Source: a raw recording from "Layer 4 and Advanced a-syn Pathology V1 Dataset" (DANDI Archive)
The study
Alpha-synuclein preformed fibrils, which seed Lewy-like aggregates, were injected into mouse primary visual cortex (V1). Neuronal calcium was then imaged in vivo, in layer 4 at 3-6 months and in another mouse line at an advanced stage.

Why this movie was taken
It is one of many recordings collected to follow V1 activity after injection. Live Scnn1a-Cre:GCaMP8s mouse 1151, 4 months after injection; the file does not say whether it received fibrils or was a control. The run is labelled DG, read as drifting gratings; stimulus times are not stored. Two-photon imaging of GCaMP8s, mainly in layer 4 excitatory neurons; it brightens when they fire and does not label aggregates. Left: fluorescence, fixed contrast. Right: same field, dF/F above each pixel's 30th percentile in this clip, black 0% to white +106%; fine speckle is noise, embossed edges are tissue motion. Excerpt of raw frames 172-771 of 1500 (10 Hz), 4 averaged per frame: 150 frames, 0.4 s apart, 0-59.6 s, so faster events are blurred. Rigidly aligned (largest shift 3 px), smoothed; bleaching not corrected. Scale not recorded; the picture may be rotated or mirrored. Not chosen for content; may be uneventful.

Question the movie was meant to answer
Which cells, if any, change in calcium signal during the run, when, how strongly, and are any changes shared between cells?

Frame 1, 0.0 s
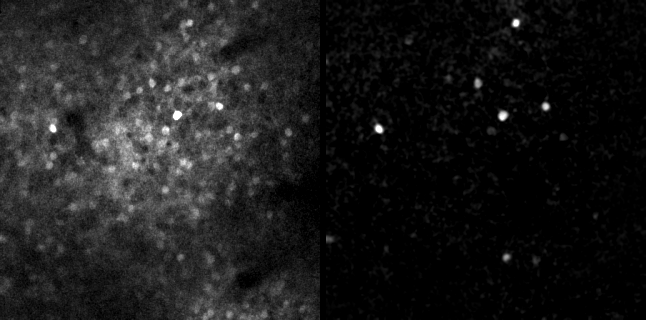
Layer 4 excitatory neurons of mouse primary visual cortex take in visual input from the thalamus and pass it on to other layers. Each tends to fire best for particular positions and features of a stimulus, so drifting gratings, if they were shown here, should recruit different subsets of cells in turn. Spikes open voltage-gated calcium channels, and calcium binding brightens GCaMP8s in the cell body; pumps then clear the calcium and the signal falls. The study asks whether seeded alpha-synuclein pathology alters this activity, but this mouse's treatment is unknown and the sensor cannot show aggregates.

The network is in a sparse state. Dozens of somata sit in a diffuse glow, probably from labelled neurites and out-of-focus cells, crossed by dark gaps that are likely blood vessels. Only about six stand clearly above their own baselines: the brightest are near or above the top of the dF/F scale, while one upper and one lower cell are weaker, and a few neighbours are faintly raised. These cells are scattered among quiet ones, so there is no field-wide synchrony. They probably fired just before or during this 0.4 s average, whether from a shared stimulus or independently; one frame cannot tell.

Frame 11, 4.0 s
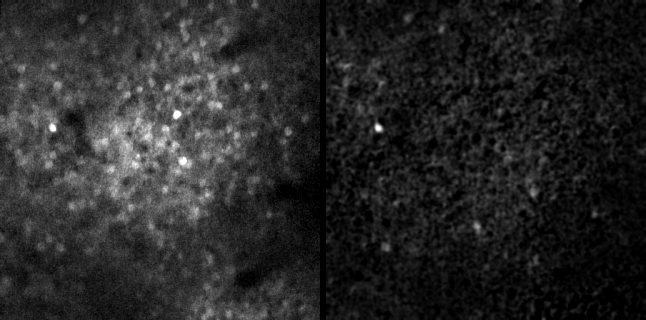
The first active group falls quiet almost together, and a smaller, different set of cells takes its place. The initial cells lose most of their signal over about 2-3 s, and only the far-left neuron is strong at 4.0 s. GCaMP8s falls by half in about 0.2 s in mouse brain [PMC10060165], so their spiking probably tapered off rather than stopping at once. The similar timing fits the end of a shared drive, such as a grating, but does not prove it.

The far-left neuron fades to about +30% by 2.8 s, then is strong again by 3.6 s, so it fires anew without its earlier partners. A lower-central neuron switches on at 1.6 s and stays moderately active, while two upper-left cells rise and fade, one reaching about +55% at 2.8 s.

At 4.0 s a faint, mesh-like rise spreads between somata, leaving many cell bodies dark. This may be neuropil activity, although a small focus shift could mimic it. The central neuron still looks bright in raw fluorescence but is near its own baseline, whereas the neuron just below it rises to about +35%, well beyond the mesh.

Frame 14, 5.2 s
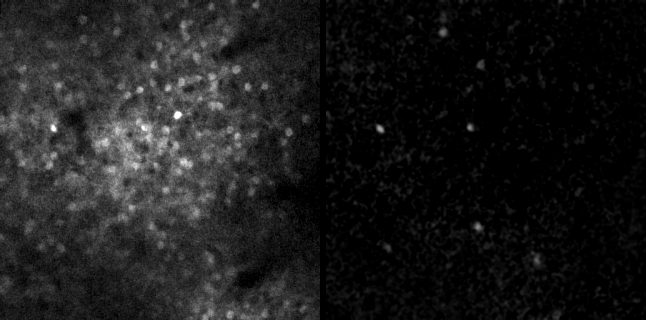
A new, loosely timed group of neurons becomes active while the far-left cell winds down. An upper neuron that was barely raised at 4.0 s strengthens by 4.4 s, as an upper-central and a lower-right neuron come on. A cell left of the bright central neuron is faint at 4.4 s and clear only at 4.8 s, so recruitment is staggered rather than synchronous. Most are already weaker by 5.2 s, consistent with brief firing followed by calcium clearance. The far-left neuron holds through 4.4 s and then drops to moderate, and the lower-central one stays moderate. A changing stimulus could recruit such a group, but so could ongoing activity.

The mesh-like rise largely vanishes within about 0.8 s. Quiet somata keep almost the same contrast against their surroundings as the glow dims, so subsiding neuropil activity fits better than a shift of focus. The neuron below the central one, raised at 4.0 s, loses about a third of its fluorescence by 5.2 s, more than the tissue around it, and falls below its reference level. It probably fired briefly and then stopped.

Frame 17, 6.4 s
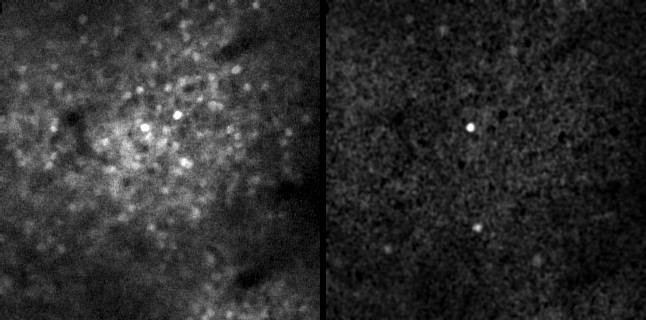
One neuron, the cell left of the bright central one, now fires far more strongly than the rest. Its moderate signal at 5.2 s reaches the top of the scale by 5.6 s and stays there through 6.4 s, so calcium entry is probably sustained by repeated spiking. Its partners do not follow: the far-left neuron fades to little above the surrounding glow, the lower-central cell stays moderate, and two upper cells rise at 5.6-6.0 s but largely fade by 6.4 s. This looks like cell-specific drive, perhaps a preferred stimulus, rather than a shared burst.

The mesh-like rise returns more broadly, building from 5.6 s, while several somata, including the bright central one, remain dark within it. Quiet cell bodies keep their contrast as the tissue between them brightens, which fits neuropil activity better than a shift of focus. The neuron below the central one brightens only about as much as the glow around it, so it need not be firing now.

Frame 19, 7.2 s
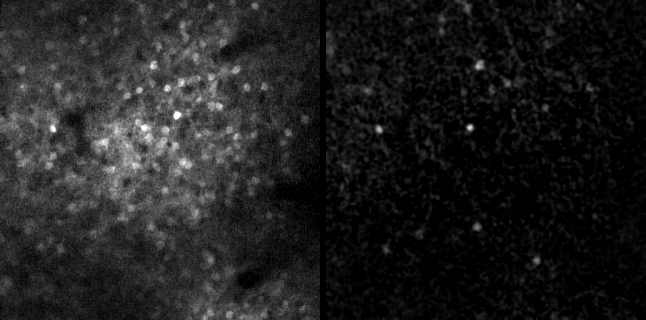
The strongly driven neuron left of the bright central cell is winding down as activity passes to other, scattered cells. Its signal stays high at 6.8 s and is clearly weaker by 7.2 s, so its firing has probably slowed and calcium clearance now outpaces entry. The lower-central cell falls by about 40%, while the far-left neuron reactivates, moderately at 6.8 s and more strongly at 7.2 s. An upper neuron flares at 7.2 s, as a lower-right cell strengthens slightly. One lower-left cell peaks at 6.8 s and fades within 0.4 s, as expected for brief firing; another declines more slowly. These offset timings again suggest overlapping, cell-specific responses rather than one shared burst.

The mesh-like rise recedes over the same 0.8 s. The neuron below the central one dims along with its surroundings, and quiet somata do not sharpen as the glow falls. Subsiding neuropil activity therefore remains the better reading, and the brief upper-cell rises seen just before are probably real firing.

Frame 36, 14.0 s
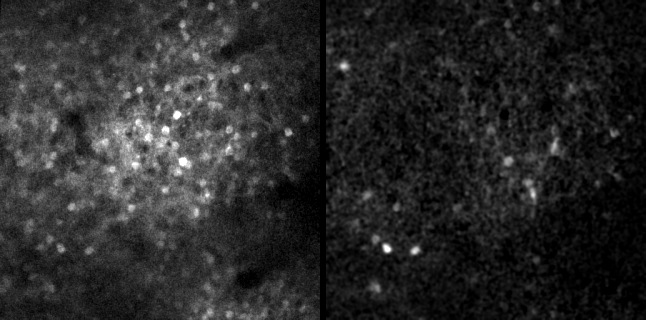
The earlier activity has largely faded by 8.4 s, then a new group takes over, and three of its neurons stay active far longer than the rest. Two neighbouring lower-left cells and one near the upper-left edge are strong by 9.6 s and still raised at 14.0 s. Calcium in them outlasts the decay expected after one brief burst, so repeated spiking probably replenishes it. One of the pair was already weakly raised from about 4 s.

Others are shorter-lived: two adjacent upper cells peak in turn, near 9.6 and 11.2 s, and fade by 12.8 s, while a cell just below the previously dominant neuron rises as that one quiets, then fades too. Near-shared onset with unequal durations fits common drive with cell-specific tuning, but chance overlap remains possible.

The mesh-like rise returns at 10.4 and 13.6-14.0 s, when the central neuron sits dark within it. Quiet somata lose no contrast then, so neuropil activity fits better than a focus shift, and the long-lasting trio's rebound to a strong signal at 13.6-14.0 s is probably renewed firing. The neuron below the central one rises with them from 13.2 s, far more than its surroundings.

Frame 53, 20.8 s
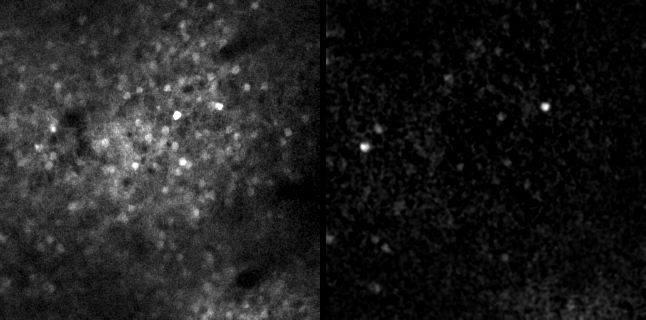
The long-active trio finally shuts down while other neurons take over in a staggered relay. The upper-left cell weakens gradually and is near baseline only by 20.8 s. The lower-left pair also fades step by step, leaving a weak trace in one cell, so spiking probably tapered off while pumps cleared the calcium. An upper-right neuron peaks at 16.4 s and is largely spent by 19.2 s. A cell to the lower left of the central neuron builds from 16.4 s to a strong plateau at 17.2-18.0 s, then falls back by 19.2 s.

The relay does not pause: a cell at the far left is already strong at 19.2 s and peaks near 20.4 s, with a weaker neighbour. A neuron right of the central one comes on at 18.0 s, eases at 19.2 s and ramps up again to 20.8 s. That right-hand neuron and the weaker neighbour both belonged to the group active at 0.0 s, so members of one group can return with different partners. Sequential stimuli or independent activity could both produce this order.

The mesh-like rise shrinks by about two thirds between 18.4 and 19.6 s. The neuron below the central one dips at 16.0-16.4 s and rebounds by 17.2 s while the mesh persists, so it is probably firing.

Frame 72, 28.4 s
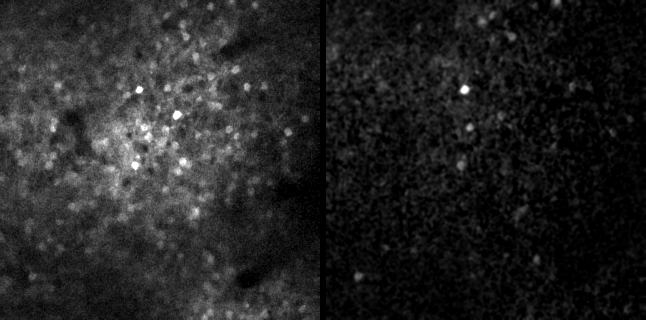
Two widely separated cells stay active, a neighbour joins one of them late, and the whole set then winds down before a different group takes over. The neuron right of the central one is at the top of the scale at 22.8-23.6 s, weakens from 24.4 s and is nearly spent by 26.8 s. Such a plateau suggests repeated spiking. The far-left cell dims at 22.0 s, partly rebounds by 22.8 s, then fades. Its neighbour, the far-left neuron of the opening group, drops out at 22.0 s, peaks at 23.2 and again at 24.8 s, and declines more slowly, so even adjacent cells follow different time courses. The lower-central cell active in the first seconds also returns briefly near 25.6 s.

After a lull near 26-27 s, a neuron to the upper left of the central one goes from moderate at 27.2 s to the top of the scale within 0.4 s and stays there through 28.4 s, probably a rapid burst followed by further spiking. Weaker cells below it and near the upper edge accompany it, perhaps sharing input.

The mesh-like rise is absent from about 21 to 24.4 s while the two active cells remain, so their signals are hard to attribute to background. It returns by 24.8 s. Elongated and crescent-like signals at 27.2-27.6 s suggest tissue motion, making the faint rises then unreliable.

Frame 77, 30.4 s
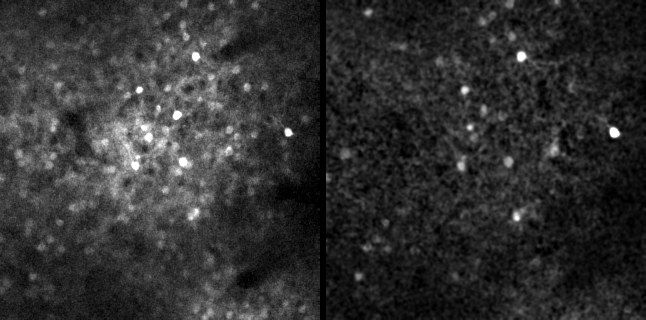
Two distant neurons are strongly recruited in turn as the previously dominant cell winds down. The far-right neuron is only faint at 28.8 s, climbs steeply by 29.2 s and stays at the top of the scale from 29.6 s, so repeated spiking probably sustains its calcium. An upper neuron follows, moderate at 29.6 s and saturated by 30.0 s. The cell to the upper left of the central one dims to about two thirds of its peak by 30.0 s, consistent with slower firing and calcium clearance. Meanwhile the cell left of the central neuron that dominated near 6 s fires strongly again, peaking at 30.0 s.

Both new cells show a thin process joined to the soma, probably a dendrite in which calcium also rises. In other pyramidal neurons, back-propagating spikes can do this. These processes, and somata that stay bright when the mesh-like rise is weaker at 29.6 s, argue for real firing.

A lower-central cell, not the one active at the start, builds from 28.8 s to near the top of the scale by 30.4 s, and the neuron below the central one rises from 30.0 s. Overlapping but staggered onsets could reflect a shared stimulus with different tuning, or coincidence.

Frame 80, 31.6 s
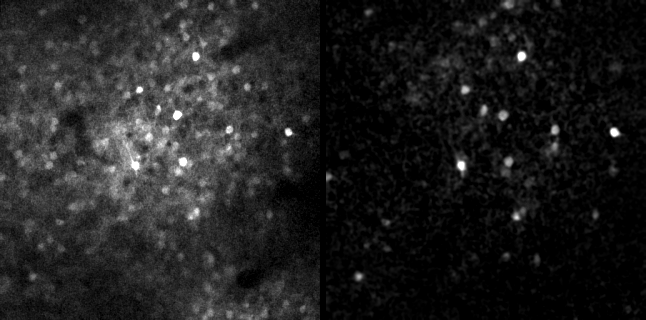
The two strongly driven neurons keep firing while a third joins them, so activity now overlaps rather than passing cleanly from cell to cell. The upper and far-right neurons stay at the top of the scale, which suggests continued spiking. A neuron to the lower left of the central one climbs from moderate at 30.4 s to saturation by 31.2 s. A thin process rising from it shows at 31.2 s, probably a dendrite sharing the calcium rise.

Weaker recruitment is staggered. The small cell that dominated near 6 s weakens to moderate by 31.2 s, just as a cell immediately left of the central neuron peaks near the top of the scale and one to its right strengthens. The cell to the upper left of the central neuron stays strong. The central neuron, mostly quiet since the first seconds, is moderately raised from 31.2 s.

The mesh-like rise collapses by 31.6 s, yet these somata persist, as does the neuron below the central one. That favours real firing over changes in background or focus. Partly shared drive is plausible, but unproven without stimulus times.

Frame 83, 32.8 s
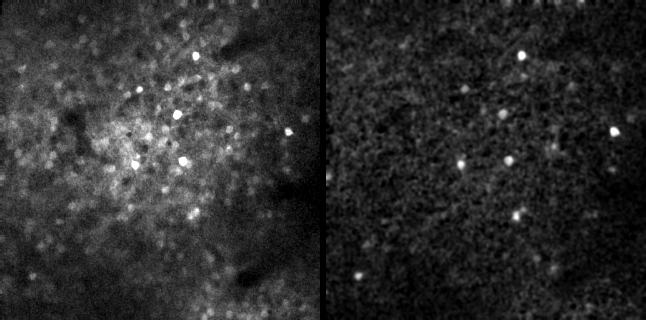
The active group holds together through this interval, with a few weaker members starting to drop out. The upper and far-right neurons stay strong throughout, about 3 s after their onsets, so continued spiking probably keeps replenishing their calcium. The neuron to the central cell's lower left stays close to the top of the scale, easing only slightly by 32.8 s. Several cells strengthen: the central neuron, a cell far to the lower left, the neuron below the central one and, most clearly, the lower-central cell, which approaches the top of the scale at 32.8 s.

Others weaken. The cell just left of the central neuron is steady until 32.4 s but much weaker at 32.8 s, and one to the right eases. Reduced spiking and calcium clearance could explain this.

The mesh-like rise returns in that same 0.4 s. Quiet somata keep, and even gain, contrast as it does, so it looks more like neuropil activity than defocus and does not explain the losses. Opposite changes in neighbouring cells at one moment also argue for cell-specific firing.

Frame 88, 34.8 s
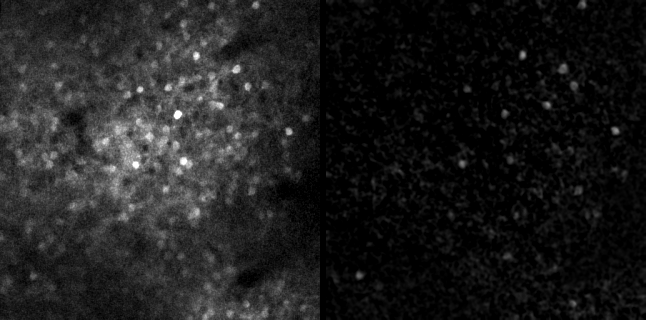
The active group winds down together, probably because spiking tapers and pumps clear the calcium. The far-right and lower-central neurons, and the one to the central cell's lower left, weaken steadily through 33.6 s. The upper neuron stays strong until then before fading, so its drive probably lasts slightly longer. By 34.8 s these cells are weak to moderate, and the lower-central cell is nearly spent. The similar timing fits the loss of a shared input, but cannot prove it.

An upper-right neuron switches on abruptly at 34.4 s and is already weaker by 34.8 s, as expected for brief firing. Its ring shape fits sensor that fills the cytoplasm and spares the nucleus. Two neighbours are modestly raised by 34.8 s.

The neuron below the central one fades while the mesh-like rise persists, again supporting firing. The mesh collapses at 34.8 s without the old group rebounding, so their decline is not just defocus. Elongated signals at 34.0 s look like tissue motion.

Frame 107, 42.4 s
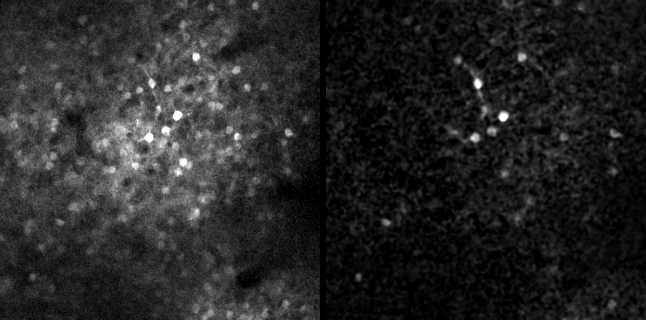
The network falls almost silent, then a compact local cluster is recruited. The earlier group loses most of its remaining signal by 36.0 s. A few cells run against this: the neuron right of the central one, active in earlier bouts near 0 and 20-25 s, rises again from 36.8 s, peaks at 37.2-38.8 s and fades by 41.2 s. A cell toward the upper right brightens briefly near 38.8-39.6 s, and a far lower-left cell is weakly raised.

The central neuron then climbs over about 1.6 s, from baseline at 40.0 s to moderate at 40.8 s and near the top of the scale by 42.0 s, suggesting repeated spiking. The neuron to its upper left follows about 0.8 s behind but rises faster, also near the top by 42.0 s. Close neighbours to the central cell's lower left are faint at 41.2 s and clear by 42.4 s. Thin processes extend from two sides of the upper-left soma, probably dendrites sharing its calcium rise. An upper neuron reactivates too.

The mesh-like rise is absent at 36.0 s and back by 42.0 s. The central neuron was already well raised before it returned, so firing explains that rise better than background or focus. The clustering could reflect shared input or local connections, but neither is shown.

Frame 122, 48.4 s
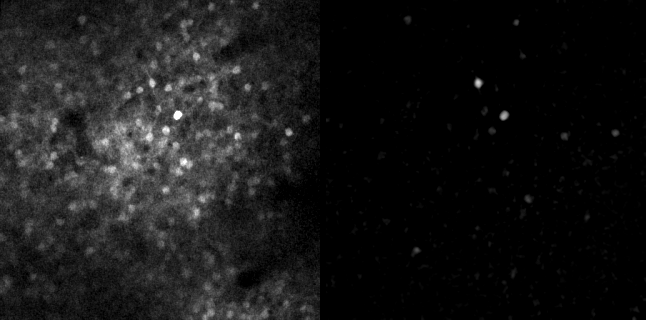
The local cluster splits: most members fall quiet, while the central neuron and the one to its upper left stay active for over 6 s. Both remain near the top of the scale through 44.4 s. The upper-left neuron dips at 45.6-46.8 s and rebounds fully at 47.2 s, whereas the central one declines with only a shallow recovery, to about half its peak by 48.4 s. One close lower-left neighbour brightens again from 46.4 s. Shared input could keep the pair active together, but their different courses show some independence.

The probable dendrites disappear by 44.4 s while their soma stays bright, then partly reappear at 47.2 s. Thin processes often clear calcium faster than somata, but could also leave focus.

The far-right neuron has two bouts, peaking at 44.0 and 46.4 s, and weakens by 47.2 s; the neuron below the central one flares at 44.0 s, and the upper neuron fades steadily afterwards. A cell just above the dendrite-bearing neuron is active only around 45.6-46.8 s. Activity thus remains cell-specific. Quiet somata stay crisp through the mesh-like rise near 46.4 s, so defocus does not explain the dip. By 48.4 s the mesh is gone, yet the central pair persists, supporting real firing.

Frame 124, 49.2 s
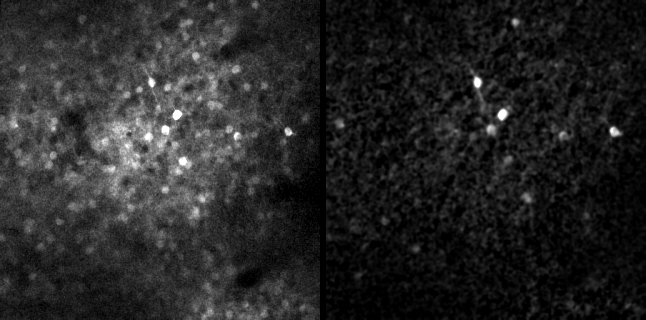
The persistent central pair is driven harder again, and the far-right neuron rejoins abruptly. The cell to the central neuron's upper left brightens by 48.8 s, as its probable dendrite toward the central cell reappears. By 49.2 s both members of the pair reach the top of the scale and a process also shows on that cell's other side, consistent with renewed spiking that raises calcium in soma and dendrites. The close lower-left neighbour strengthens in step, and the neuron near the upper edge climbs to about +60%. The far-right neuron stays weak until 48.8 s and then jumps within 0.4 s, suggesting a burst. This near-coincident rise fits shared input, but upper-left and lower-left cells stay weak, so recruitment remains selective.

The mesh-like rise spreads across the field by 49.2 s, probably because neuropil is active too. It inflates weak signals, including a faint far-left cell, but it cannot account for the pair's large rise, which had begun at 48.8 s while the mesh was absent.

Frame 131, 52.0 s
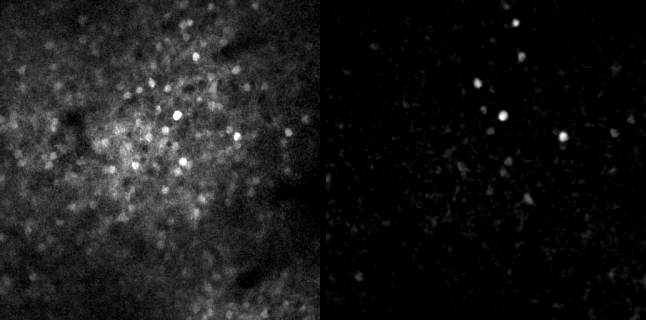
The central pair keeps firing while its earlier partners drop out and others replace them. The far-right neuron declines steadily after its jump and is weak by 51.6 s, as expected when spiking subsides and pumps clear the calcium. The close lower-left neighbour fades from 50.4 s. Meanwhile a cell farther to the right of the central neuron, not the one active at 20-25 s, climbs from moderate at 49.2 s to near the top of the scale by 50.4 s and holds there, suggesting repeated spiking. The neuron near the upper edge reaches the top of the scale by 50.4 s and then eases, as another upper cell below it rises and persists at a moderate level.

A small soma between the central pair builds from 50.4 s, peaks at 51.2 s and is largely spent 0.8 s later, so its firing was probably brief. The probable dendrites pointing toward it disappear by then, and their parent soma weakens by 52.0 s.

The mesh-like rise collapses after 50.8 s while the right-hand neuron stays near the top of the scale, which favours real firing. Staggered replacement again fits differently tuned cells, though independent activity remains possible.

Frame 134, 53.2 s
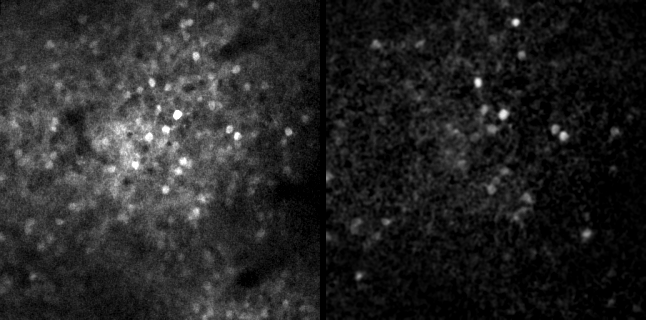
The central pair and the upper-edge neuron stay active while new, scattered cells join, so the network again changes membership without a shared burst. The central neuron stays strong, dipping slightly at 52.4-52.8 s and recovering by 53.2 s, while its upper-left partner dips at 52.4 s and recovers more fully, consistent with continued spiking. A lower-right cell switches on at 52.4 s, peaks near 52.8 s and eases only slightly by 53.2 s. The small soma between the pair brightens again from 52.8 s and stays moderate, so its earlier flare was not isolated.

The neuron farther right of the central one weakens as its immediate neighbour rises to a clear signal by 53.2 s. These adjacent cells thus differ in timing, perhaps through different tuning. The upper cell fades a little.

The mesh-like rise returns from 52.8 s, with a diffuse patch to the central neuron's lower left. Quiet somata remain crisp, which suggests neuropil activity, but the faint upper-left signals appearing with it are uncertain.

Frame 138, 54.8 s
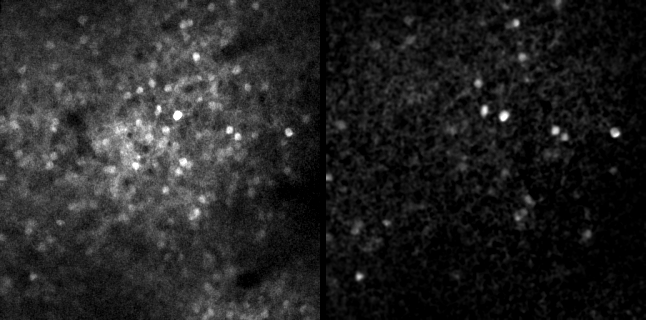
The central pair begins to diverge: the central neuron stays near the top of the scale, while its upper-left partner is strong through 53.6 s and then falls to moderate by 54.8 s, as expected when spiking slows and pumps clear the calcium. The small soma between them takes the opposite course, rising from moderate at 53.6 s to near the top of the scale at 54.4 s, its third and strongest bout since about 50 s.

The adjacent cells to the right exchange dominance too. The earlier-active one declines from 54.0 s as its neighbour saturates at 54.0-54.4 s, then eases. Such offsets between close neighbours fit different tuning, but not uniquely.

The lower-central cell also peaks briefly at 54.0 s. The far-right neuron builds gradually from 53.2 s and strengthens further at 54.8 s, when a lower-left cell rises with it. The upper-edge and lower-right cells fade. The mesh-like rise barely changes as those two cells brighten, so firing explains them better than a field-wide background change.

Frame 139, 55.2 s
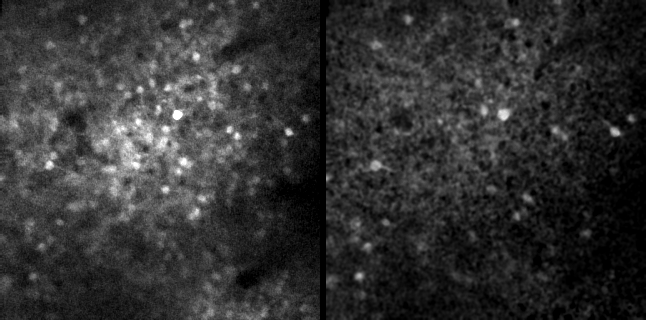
A left-hand neuron below the probable vessel switches on within 0.4 s, going from near baseline to a strong signal, while several of the previous group weaken. Thin processes extend from both sides of its soma, probably dendrites sharing a spike-driven calcium rise. The far-right neuron stays strong and also shows a thin process, and a small neighbour beside it becomes active.

The small soma between the central pair eases from its peak, consistent with the end of its third bout since 50 s. The central neuron holds its strong signal, its upper-left partner sinks further toward the surrounding glow, and both adjacent right-hand cells fade together.

The mesh-like rise returns abruptly, sparing the probable vessel, and is now among the strongest of the clip so far. Quiet somata keep their contrast within it, so widespread neuropil activity is the better reading; a focus shift should have blurred them. The losses in individual cells are therefore probably real slowing of spiking, though the brighter background also lifts faint signals such as those at the lower left.

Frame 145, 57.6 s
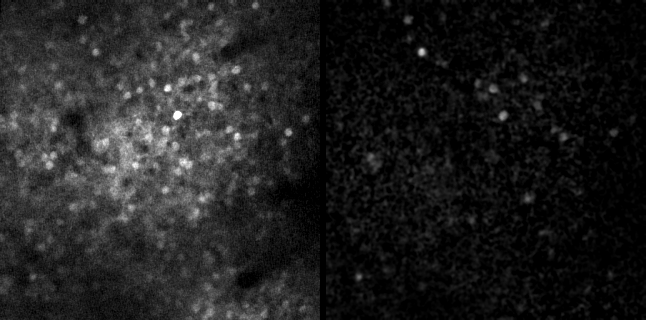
Activity passes to an upper-left neuron while most of the 55.2 s group winds down. This neuron is strong at 55.6 s, saturates by 56.0 s and holds through 57.2 s before easing, so repeated spiking probably sustains its calcium. A cell nearer the upper edge is active alongside it at about 55.6-56.8 s. A neuron just above the central one responds more briefly, clear from 56.0 s, peaking at 56.8 s and already weaker 0.4 s later.

The left-hand cell loses its distinct processes by 55.6 s, when its soma peaks, and then dims. An immediate neighbour brightens as it fades, peaking at 56.8 s, another example of adjacent cells firing at different times. The far-right and lower-left neurons fade from 56.0 s, and the small soma beside the central neuron falls quiet. The central neuron is strong until 56.0 s and then drops to moderate, probably as its spiking slows.

The mesh-like rise, strongest at 55.6 s, thins and is nearly gone by 57.6 s. The upper-left neuron outlasts it, which favours firing; the elongated signals at 56.4 s look like motion.

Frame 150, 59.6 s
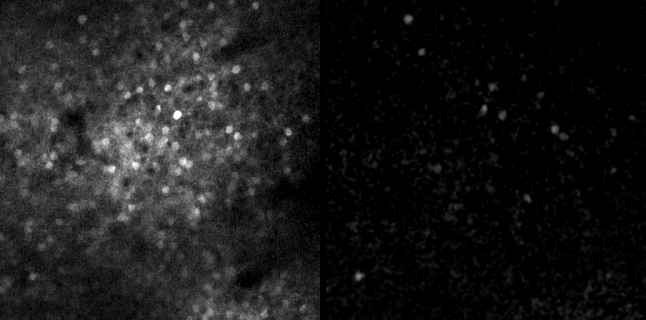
The network ends the clip in another sparse state, with a few cells firing weakly and briefly at different times. The upper-left neuron fades steadily from 57.6 s, probably because spiking has slowed and pumps clear its calcium, while the cell nearer the upper edge rises again by 58.4 s and holds. The central neuron keeps a moderate signal through 58.4 s, then weakens just as the small soma to its left, active in three bouts since about 50 s and also near 31 s, emerges at 58.4 s and peaks at 59.2 s. One of the two adjacent right-hand cells jumps at 58.8 s and decays by 59.6 s, as expected for a short burst. The mesh-like rise flickers back at 58.8 s and is gone by 59.2 s, yet both cells remain, which favours firing.

Over the minute, many cells change strongly. Some are recruited in overlapping groups, but never all together. Without stimulus times or treatment, neither gratings nor pathology can be assigned as the cause.

